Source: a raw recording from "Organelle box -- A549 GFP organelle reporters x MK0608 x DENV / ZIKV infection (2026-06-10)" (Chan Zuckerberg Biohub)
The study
Live A549 human lung adenocarcinoma cells carry one GFP organelle marker and one mCherry virus reporter. Wells combine MK-0608, an inhibitor of viral genome replication, or its solvent DMSO with no infection or the virus matching the reporter. Imaging is by spinning-disk confocal.

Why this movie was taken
It is one of 16 fields of well D5, Zika virus with 30 µM MK-0608; the other conditions with this marker are uninfected with DMSO, uninfected with drug, and Zika with DMSO. Fields of one well may overlap and are not independent replicates. Top left: GFP-TOMM20 (mitochondrial outer membrane), maximum projection that may not span the cells' depth. Top right: label-free phase, one plane. Bottom left: mCherry pAL17, a ZIKV translocation sensor; from general knowledge, such sensors are anchored in the endoplasmic reticulum and enter the nucleus once cut by the viral protease. Bottom right: merge, GFP green, mCherry magenta. Four frames, at 0, 6, 12 and 18 h after the first; filming began a few hours after virus addition, dose not given. 0.352 µm per pixel. Gamma 0.7, fixed contrast, bright parts can saturate; no bleaching, drift or focus correction. Cells may move, divide or detach between frames.

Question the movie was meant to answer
In Zika-exposed cells given MK-0608, what happens to the sensor's location, the mitochondria and the cells over 18 h?

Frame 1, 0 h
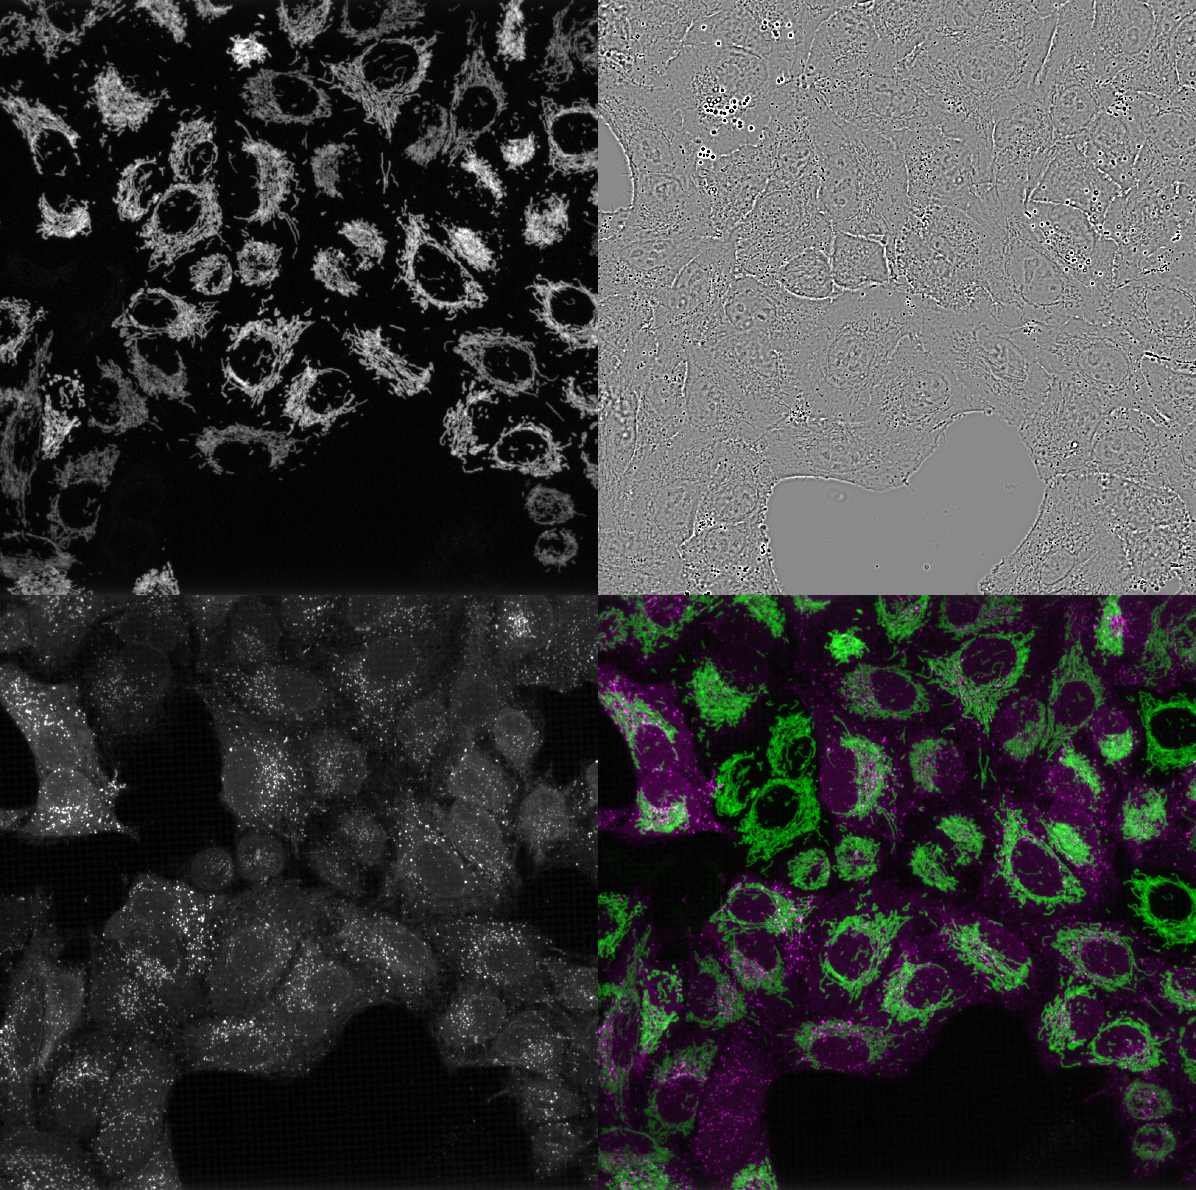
These A549 lung epithelial cells form a nearly confluent sheet around a cell-free gap, and the experiment asks whether blocking Zika genome replication keeps them looking uninfected. After entry, Zika's RNA is translated at the endoplasmic reticulum, yielding the NS2B-NS3 protease and the NS5 polymerase. MK-0608, a nucleoside analogue, acts on that polymerase after conversion to its triphosphate, so the incoming genome could still make a little protease but should not be amplified. Cutting of the sensor would send mCherry to the nucleus.

At the start, the mitochondria look healthy: TOMM20 outlines long, often interconnected filaments wrapped around nuclei or gathered to one side, with only some short fragments. Two pairs of small, rounded neighbours are probably recent daughter cells, suggesting the population is cycling. The sensor appears as diffuse signal plus many cytoplasmic puncta, perhaps aggregates or lysosomal mCherry. Some nuclei are as bright as their surroundings, but none stands out as strongly filled; cytoplasm above or below could contribute, so this baseline haze is not evidence of cleavage. Expression is uneven: several TOMM20-bright cells carry almost no sensor and cannot report infection, while a few sensor-positive cells have very little TOMM20. No widespread cell damage is evident, though one frame cannot show whether the drug is responsible.

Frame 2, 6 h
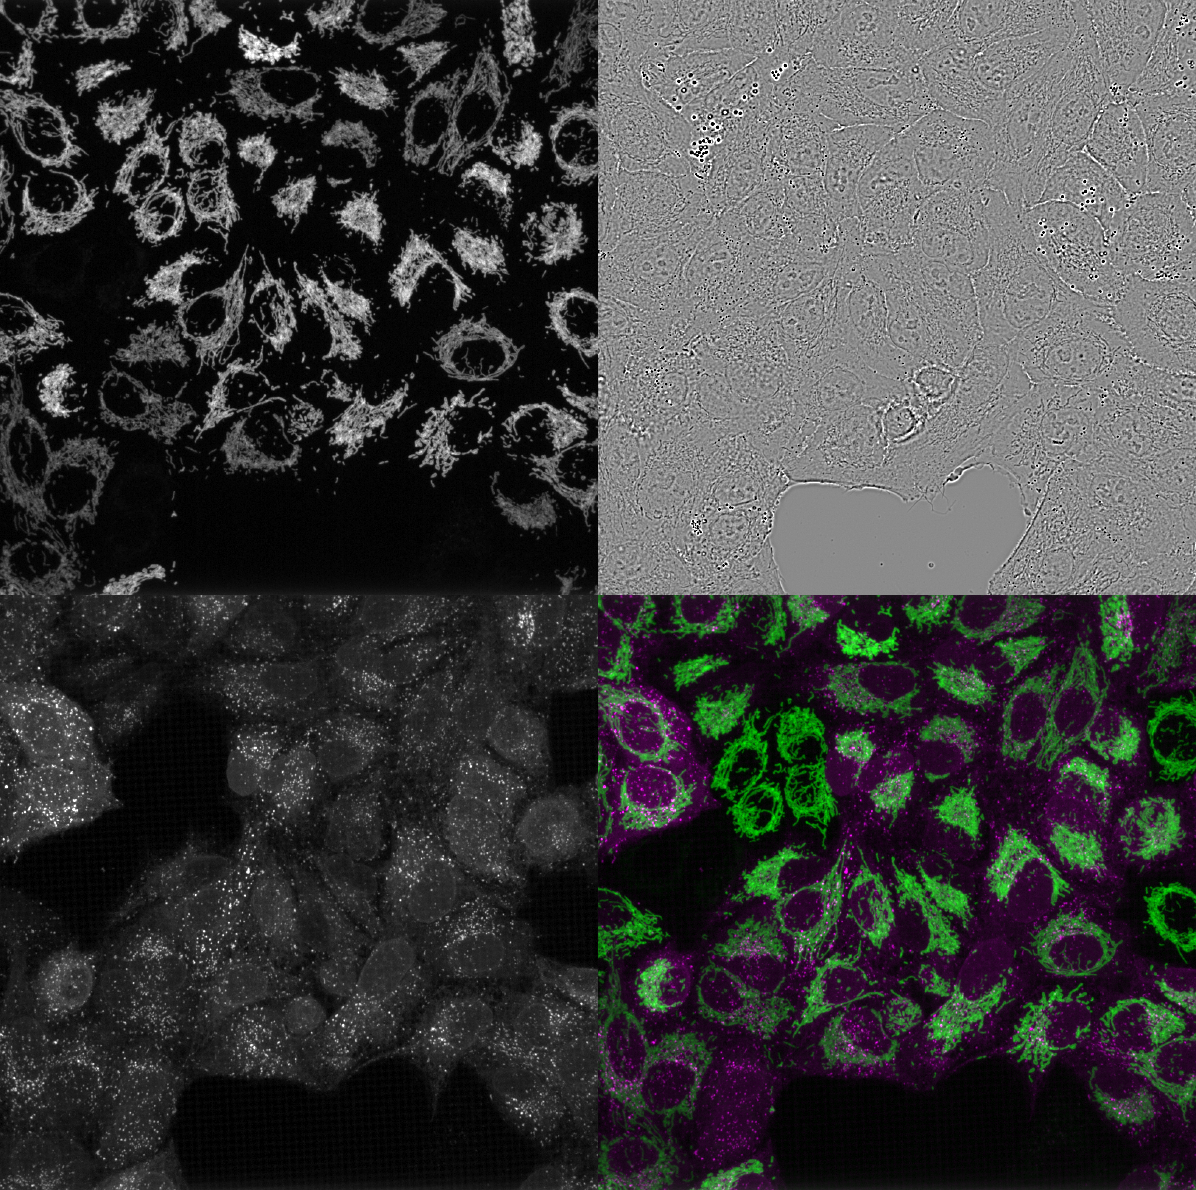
The sheet is still behaving like a growing epithelium, with no widespread sign of viral damage six hours on. Cells have spread over the small opening at one side and pushed part of their margin into the larger gap, whose visible area falls from about 3,500 to 2,600 µm². The small rounded pairs seen earlier can no longer be picked out, consistent with flattening after division, while two rounded neighbours near the gap are probably new daughters. The sensor-poor, TOMM20-bright cluster now has four cells instead of three, also suggesting a division.

TOMM20 still outlines mostly filamentous networks, reshaped as cells move and crowd, with short fragments in a minority, so there is no general mitochondrial fragmentation or collapse. Most sensor remains cytoplasmic and punctate. A few smooth, nucleus-sized areas are modestly brighter than their surroundings, including one beside the sensor-poor cluster and one near the rounded pair. Limited cleavage is possible there, but so is signal from thicker cell regions. Widespread protease activity is not evident. Too little time is a poor explanation, because in a Zika field given only solvent many nuclei already stand out clearly at this time. MK-0608 restraining replication fits better, provided both wells took up similar amounts of virus.

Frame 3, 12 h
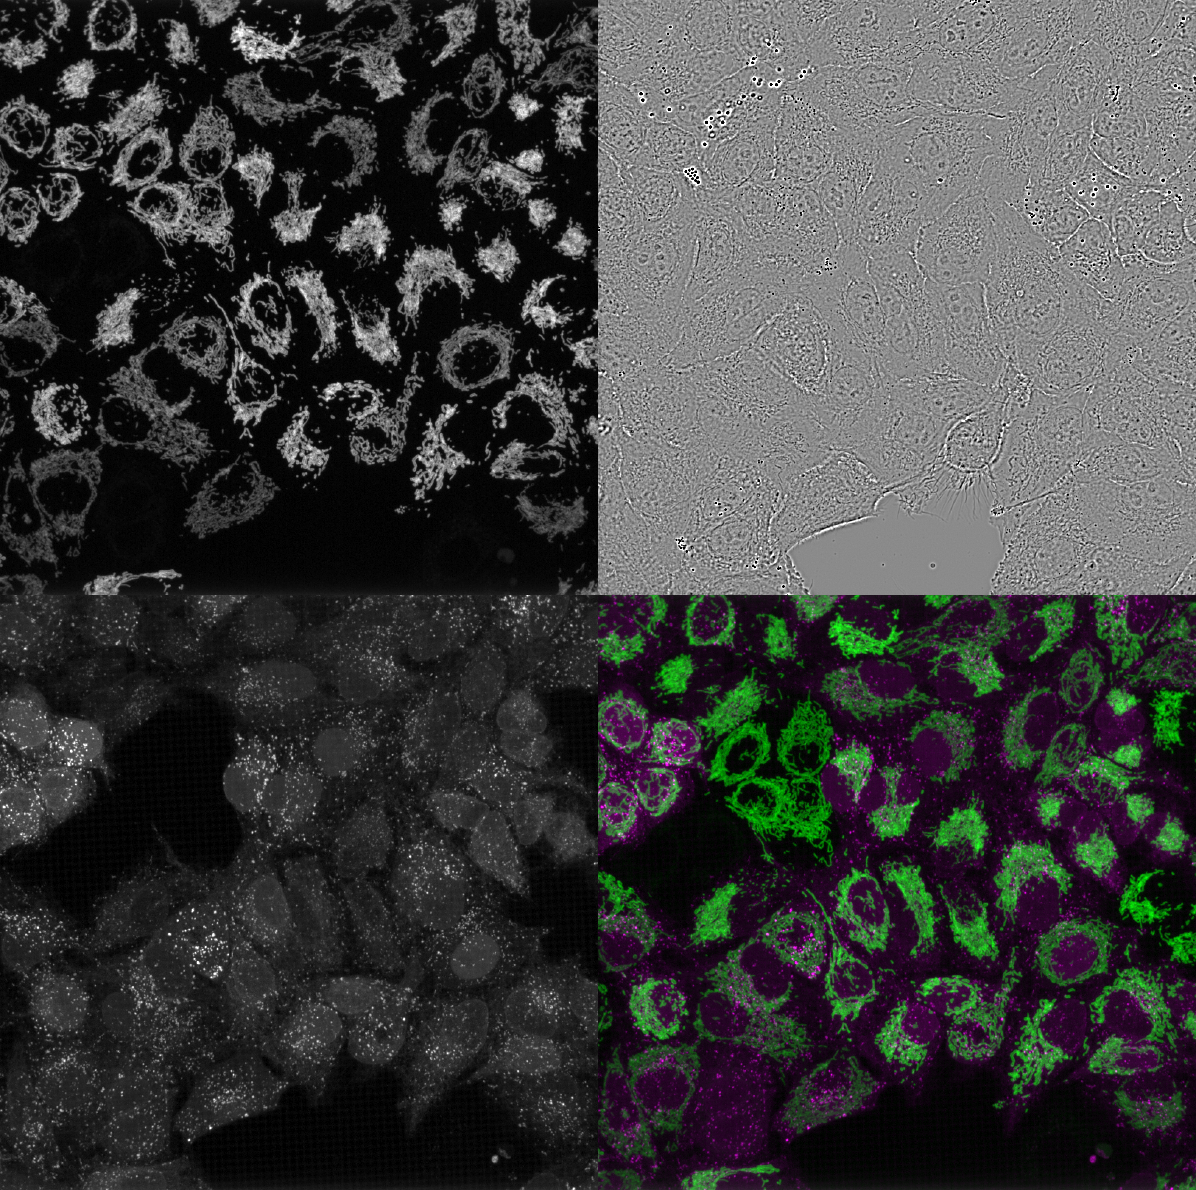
The sensor is beginning to shift toward nuclei in a subset of cells while the epithelium keeps growing. More nuclei now stand out as smooth mCherry discs inside TOMM20 rings, notably in the sensor-bright group, beside the sensor-poor cluster and near the gap. The contrast is modest and the cytoplasmic puncta persist. Cell thickness may add to it, and a few nuclei reach similar contrast in uninfected fields, so cleavage is still tentative. If real, low-level viral protease from incoming genomes or incomplete replication block could release this mCherry. A Zika field given only solvent is far ahead at this time, with many strongly filled nuclei, so MK-0608 probably delays the process.

Two sensor-bright cells have become four smaller ones, so both probably divided, and several small cells on the opposite side also suggest recent divisions. The shift toward nuclear mCherry has not stopped the population growing. Cells keep narrowing the gap, to about 1,500 µm², and at its margin one rounded, thick-edged cell stands on a fan of thin fibres, probably retraction fibres left as it drew in.

Mitochondria remain networked, and the share of short pieces across the field is no higher than before. Several cells near the gap nevertheless hold shorter, thicker segments, a local change that may reflect stress, infection or light exposure.

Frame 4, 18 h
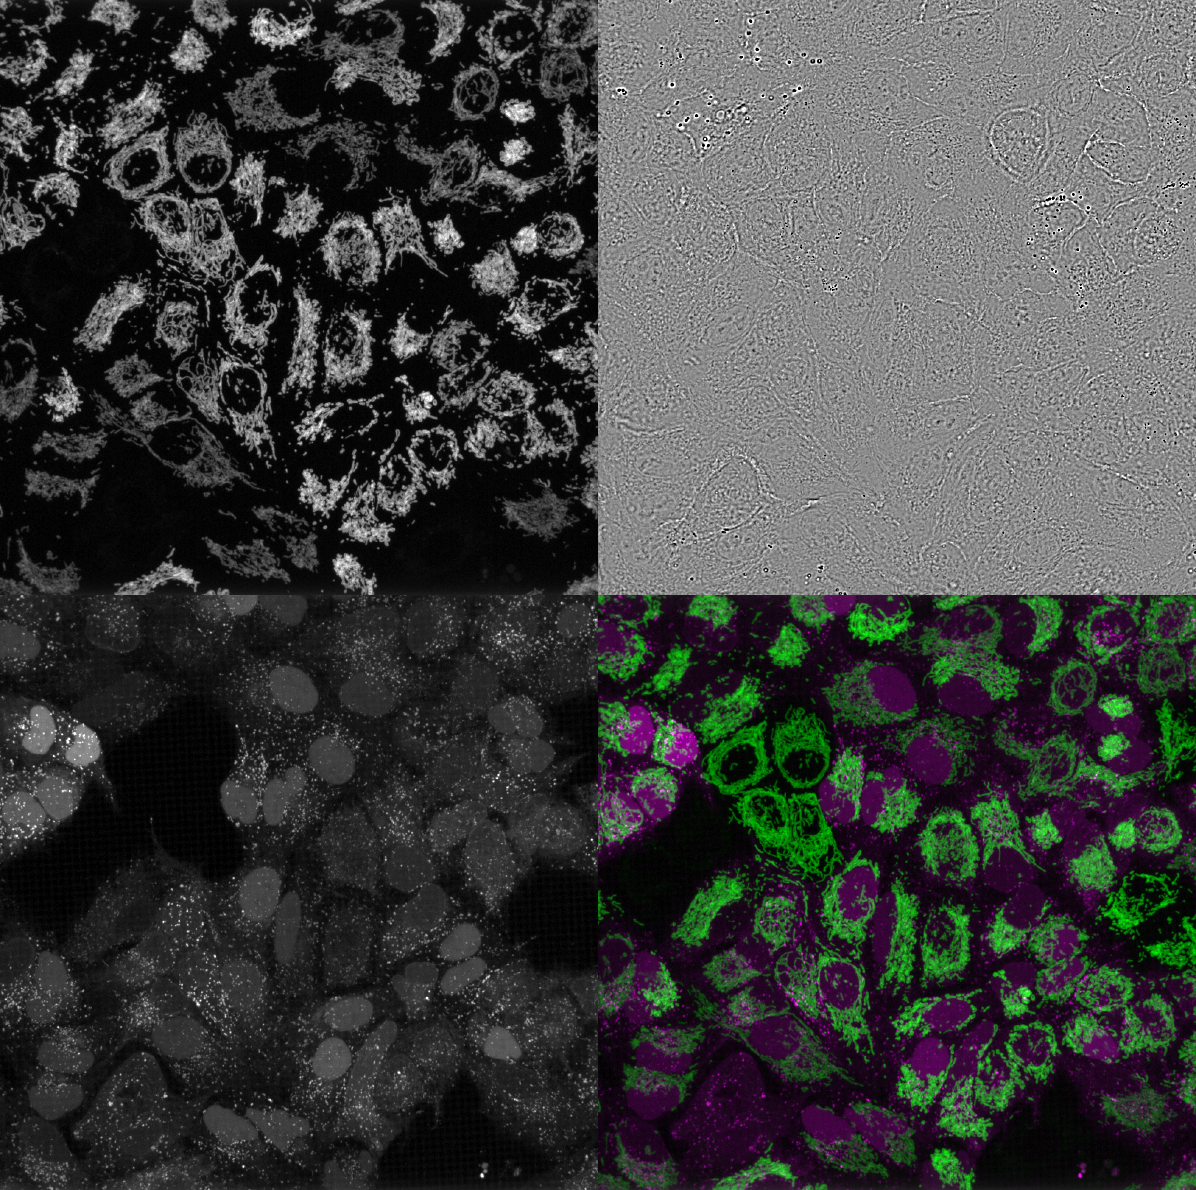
Sensor mCherry is now clearly collecting in nuclei: many stand out as smooth, sharp-edged ovals, at least ten of them roughly three or more times brighter than their surroundings, which makes cell thickness a weak explanation. Uninfected fields with solvent or with MK-0608 have no such nuclei at this time, so the change depends on the virus and fits NS2B-NS3 cleavage. The solvent-treated Zika field looked like this about twelve hours earlier, so the drug probably delays protease build-up without abolishing it; residual replication or slow cleavage by protease from incoming genomes could do this. Puncta persist, as in uninfected cells, and some cells, including a large flat one with little TOMM20, remain mainly cytoplasmic. In the sensor-bright group the two brightest nuclei are indented beside clustered puncta. Zika replication vesicles can cluster on one side of the nucleus in A549 cells (PMC13288479), but uninfected nuclei can be lobed too.

The cells have filled the visible gap, the last of it with cells carrying little sensor, and paired neighbouring nuclei suggest further divisions. Nuclear mCherry therefore accompanies growth, without widespread rounding or loss.

Near the former gap, mitochondria are short and bead-like, while the sensor-poor cluster keeps long filaments. Across the field the rise in short pieces is slight and similar to that in uninfected fields, where beaded cells also occur, so infection is not needed to explain it. The networks have not collapsed.

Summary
The mCherry sensor, as generally understood, stays at the endoplasmic reticulum until NS2B-NS3 protease cuts it and sends mCherry to the nucleus. MK-0608 should limit protease by preventing genome amplification, though incoming genomes can still be translated. At 0 h, A549 cells formed a sheet around a gap, with mostly filamentous TOMM20 networks and diffuse plus punctate sensor. By 6 h, the sheet was spreading and probably dividing, and only a few nuclei were modestly brighter than their surroundings. By 12 h, more nuclei stood out as smooth discs, still with modest contrast, and two sensor-bright cells had become four. By 18 h, many sensor-positive nuclei were sharp-edged, at least ten of them roughly three or more times brighter than their surroundings, while puncta persisted. The cells had filled the visible gap without widespread rounding or loss. Mitochondria looked short and beaded in some cells near the former gap, but the field as a whole barely changed. Control fields place the sensor change: uninfected cells, with or without drug, do not show it, and Zika-exposed cells without drug show it about twelve hours sooner.

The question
The sensor was mainly cytoplasmic at 0 h, possibly nuclear in a few cells at 6 h, modestly nuclear in more at 12 h and clearly nuclear in many at 18 h. A second field of this well did the same by 18 h. One uninfected field with solvent and one with drug had no strongly filled nuclei at 18 h, so the change depends on Zika and is very probably viral cleavage. In a Zika field with solvent, many nuclei were filled by 6 h and most sensor-positive ones by 12 h. MK-0608 therefore appears to delay protease build-up, without preventing it by 18 h. Whether the late signal comes from residual replication or from incoming genomes is not shown. In Vero cells, 11 µM of this compound almost completely blocked Zika antigen (PMC4862633), so a sensitive sensor, a high dose of virus or weaker drug activation here are all possible.

Mitochondria remained largely networked: short pieces rose only from about 7% to 8% of TOMM20 area, as in uninfected fields, against about 7% to 13% in Zika with solvent. Zika also fragments mitochondria in neural cells (PMC7785723). Cells divided and closed the gap, but other conditions close gaps too. Granular, collapsing cells appeared in the solvent-treated Zika field and not here, which fits protection by the drug. Each condition is one well and only one or two fields were compared, so replicate wells are needed.

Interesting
Nuclear mCherry rises in many sensor-positive cells over a similar period, yet a large flat cell with little TOMM20, among others, stays mainly cytoplasmic at 18 h. It may be uninfected, or cleave or import the sensor poorly. I am confident of the difference, not its cause. In the sensor-bright group two neighbours filled strongly and two less so, as if sisters had inherited similar infections; lineage is a guess. Single-cell tracking followed by NS3 and viral RNA staining, plus a cleavage-resistant sensor, would test both.

Cells near the former gap hold beaded mitochondria, while the sensor-poor, TOMM20-bright cluster keeps long filaments. Beaded cells also occur in uninfected fields, so position, light stress or clonal differences may matter more than virus or drug. Nucleotides related to MK-0608 can inhibit mitochondrial RNA polymerase (PMC3499576), but the drug-only field shows no general fragmentation by 18 h. Measure mitochondrial length cell by cell across conditions, with reduced illumination.

Clusters of refractile granules in a few cells look sparser or more scattered by 18 h. They may be lipid droplets, vacuoles or lamellar bodies, which A549 cells can make. Similar granules occur in uninfected cells, and the decline is uncertain because focus changes. Focus stacks with neutral-lipid and lysosomal dyes would identify and count them.

